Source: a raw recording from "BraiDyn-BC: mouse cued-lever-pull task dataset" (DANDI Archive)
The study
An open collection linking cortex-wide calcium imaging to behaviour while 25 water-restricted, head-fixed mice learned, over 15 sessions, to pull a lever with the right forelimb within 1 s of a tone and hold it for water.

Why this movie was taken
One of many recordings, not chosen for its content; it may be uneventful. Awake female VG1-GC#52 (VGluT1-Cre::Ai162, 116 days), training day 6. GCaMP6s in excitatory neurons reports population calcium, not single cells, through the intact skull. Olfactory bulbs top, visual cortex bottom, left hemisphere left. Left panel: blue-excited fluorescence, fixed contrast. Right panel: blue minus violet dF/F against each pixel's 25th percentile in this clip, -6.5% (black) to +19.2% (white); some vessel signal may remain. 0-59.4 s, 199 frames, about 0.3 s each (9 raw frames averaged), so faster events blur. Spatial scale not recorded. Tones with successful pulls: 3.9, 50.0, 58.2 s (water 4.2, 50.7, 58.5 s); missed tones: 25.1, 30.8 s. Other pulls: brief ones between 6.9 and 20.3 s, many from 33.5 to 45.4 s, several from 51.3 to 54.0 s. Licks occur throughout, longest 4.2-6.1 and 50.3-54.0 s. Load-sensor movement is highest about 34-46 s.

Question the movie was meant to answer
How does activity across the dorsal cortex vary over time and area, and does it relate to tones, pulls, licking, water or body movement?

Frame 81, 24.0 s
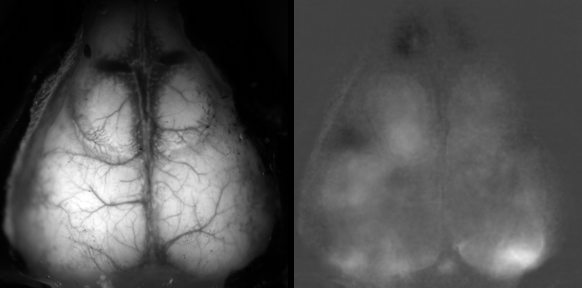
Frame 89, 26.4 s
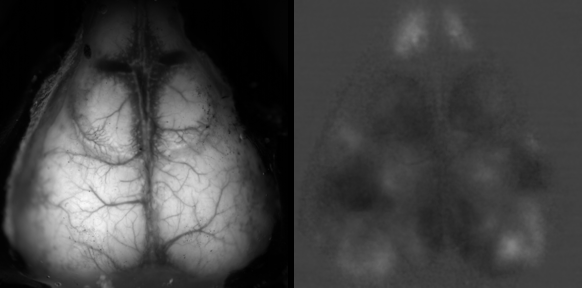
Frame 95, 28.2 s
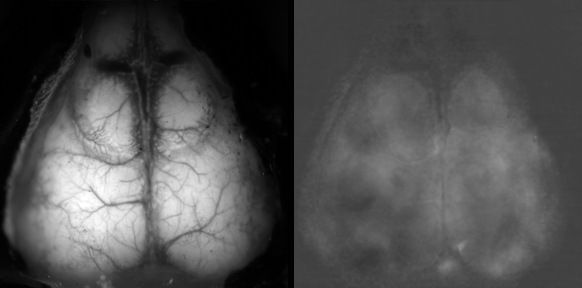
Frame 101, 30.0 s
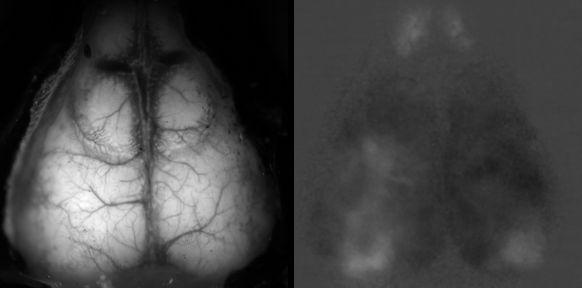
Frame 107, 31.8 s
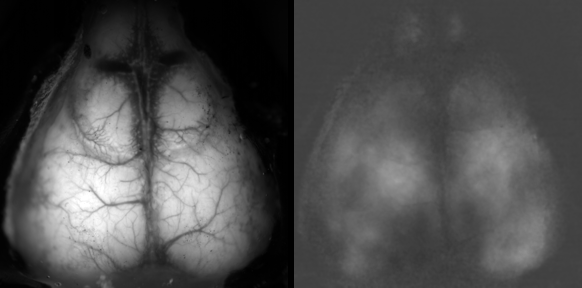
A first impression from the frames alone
Visual burst over a somatosensory trough recurs before self-started licking. Frames at 23.7, 27.0 and 30.3 s show right visual activity while somatosensory cortex is below reference, each followed by licks (23.9, 27.9 and 31.1 s); 1.2 s is an earlier example, with licks at 2.3 s. The notes count about nine such episodes, all overlapping or followed by licks within about 1.5 s, against about half expected by shifting lick times. Quiet-wake states are known, but a spatially specific state that tends to end in action could be a pre-movement pause. Licking is frequent in this clip, so the predictive value could be overstated.

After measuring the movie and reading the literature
Pre-lick visual bursts add nothing beyond quiet
In one mouse, all eight moments when visual cortex was brighter than a dim limb-touch cortex were soon followed by licking, six of them by self-started licks, but quiet limb cortex without the visual burst was followed by licks just as reliably, the mouse was licking about every 3.5 seconds, and only one of three other task recordings showed the link, mostly for licks after a tone.

What failed first: in this clip the visual burst was not needed. Eight of eight episodes with right visual cortex brighter than a dim limb cortex were followed by a lick within 1.5 s, six by self-started licks, but so were 11 of 11 limb troughs without the visual excess. Once time since the last lick and quiet limb cortex were both matched, the burst added nothing (5 of 5 against 5.0 expected, or 6 of 6 against 5.3). Pupil, eye, face and whole-session tests could not be run.

What is real: at 1.2, 23.7 and 27.3 s right visual cortex is 3-9% above reference while both limb areas are below theirs. The bursts at 1.2 and 23.7 s appear at nearly full size in uncorrected fluorescence, with image shift at most 0.05 pixel. Processing still matters: 15 of 24 qualifying frames survive without violet correction, and a reference taken as the lowest quarter of a one-minute excerpt guarantees some 'troughs'. The lick association is also above chance here: 8 of 8 against 4.6 with shifted licks, and 6 of 8 self-started against 3.4 (p=0.058) or 2.2 from onset (p=0.005). This agrees with the first reader and corrects my earlier count.

The simplest account is behavioural. Between 10 and 34 s licks came every 3.46 s on average (CV 0.09), close to the task's random 3-4 s wait; that the mouse was timing this wait is inference. At least 2 s after a lick, 22 of 22 lick-free frames in that stretch led to another lick. Bursts follow the previous lick as tightly as they precede the next, and six of eight episodes end in an abrupt limb rise, so the lead is partly circular. Against this account, matching on time alone leaves 6 of 6 against 3.2 (p=0.02).

Other movies give limited tests. The link is above chance in one of three task movies (16130901, 7 of 8), where six of seven hits were tone-linked and tones require withheld pulling. It is at chance in 16130940 (4 of 6) and 16131147 (1 of 12) at the main threshold. Only four self-started licks occur there, one preceded by the state. The resting movie has five episodes and one lick, too few to test.

Self-initiated action is already known to be preceded by predictive limb and motor activity (PMC9671502), with visual cortex the latest predictor; arousal can move visual and somatosensory cortex differently. What remains is a spatial pattern in one clip, of unknown cause, with no demonstrated extra predictive value.

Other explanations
A. The visual burst over the trough adds to lick probability (about 7%). For: 8 of 8 here; 7 of 8 in 16130901, where quiet frames with the burst give 0.70 against 0.19 without (shift p<0.01) and time-only matching gives p=0.001-0.006. Against: 6 of those 7 are tone-linked and tones come after pulls are withheld; time-and-quiet matching gives p=0.22-0.38; 16130940 and 16131147 are at chance; quiet without the burst predicts as well in the main clip.

B. A quiet, limb-low pre-action state without a visual requirement (about 30% as more than a by-product of licking rhythm). For: 10 of 10 here, 7 of 9 in 16130901 (p=0.005). Against: 5 of 5 in 16130940 is p=0.08, 0 of those 5 self-started; 2 of 20 in 16131147.

C. Eye or face movement or arousal drives the visual burst (about 40% as proximate cause; untested). For: brief, sometimes one-sided, in a dark box. Large bursts also occur without a prompt lick: 16130940 48.9 s, 17.2%, next lick 2.5 s; 16130913 5.4, 8.4 and 35.4 s, next lick at least 17 s (that mouse hardly licked). No eye video available.

D. Blood flow, motion or display (<3% for the bursts at 1.2 and 23.7 s, 7.8 and 8.0% uncorrected). Correction does affect trough depth and which frames qualify (15 of 24 shared), so the exact episode limits depend on processing.

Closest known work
Nearest: PMC9671502 (opened in passages): wide-field calcium before self-initiated lever pulls in mice. Same: activity before self-initiated pulls and licks predicts them; motor cortex inhibited from about 5 s before pulls; limb cortex most informative; pulls occur at particular phases of slow oscillation. Differs: visual cortex decodes latest; many sessions and lockout controls; no visual-burst-over-limb-trough state in the passages read. Left as new: only that spatial pattern, whose added value is not shown here.

PMC5883328 (opened in passages): arousal depolarises then hyperpolarises primary visual cortex but only hyperpolarises somatosensory cortex. Same: the two can move differently with state. Differs: voltage imaging, no licking.

PMC10506534 (opened in passages): saccade-responsive neurons in mouse visual cortex, with displays; bears on a rival only.

PMC11136495 (opened in passages): neuron groups aligned to twitch, whisk, walk and pupil epochs; no matching state found in the passages read.

PMC8285666 (abstract only): orofacial sensorimotor suppression before cued delayed licking.

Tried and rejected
My first draft used a rule counting licks already under way, which gave p=0.13 and led me to say that 'about half expected' was not reproduced; onset-only counting reproduces it, so that statement is withdrawn. Also tried: thresholds 1-3%, 25th- and 50th-percentile references, onset and end anchoring, self-started and tone-linked licks, bilateral visual activity (main 1.00 vs 0.69, contrast p=0.16; 16130901 0.60 vs 0.31, p=0.048), limb trough alone, matching on time since lick, and the uncorrected panel. With a median reference, 16130940 also reached 9 of 9 (end-anchored, threshold 1%, p<0.005), but only 1 of 9 from onset and 3 of 9 self-started; this counts mildly for rival A or B. Many variants were run without multiple-test correction, and shifting a near-periodic train in one minute makes p values rough. Regions were hand-placed. First-draft 'already known' was too strong: no paper opened reports this exact state. In the anaesthetised movie the two peaks found (31.8, 56.1 s) followed flashes, while the first flash (3.8 s) gave no peak.

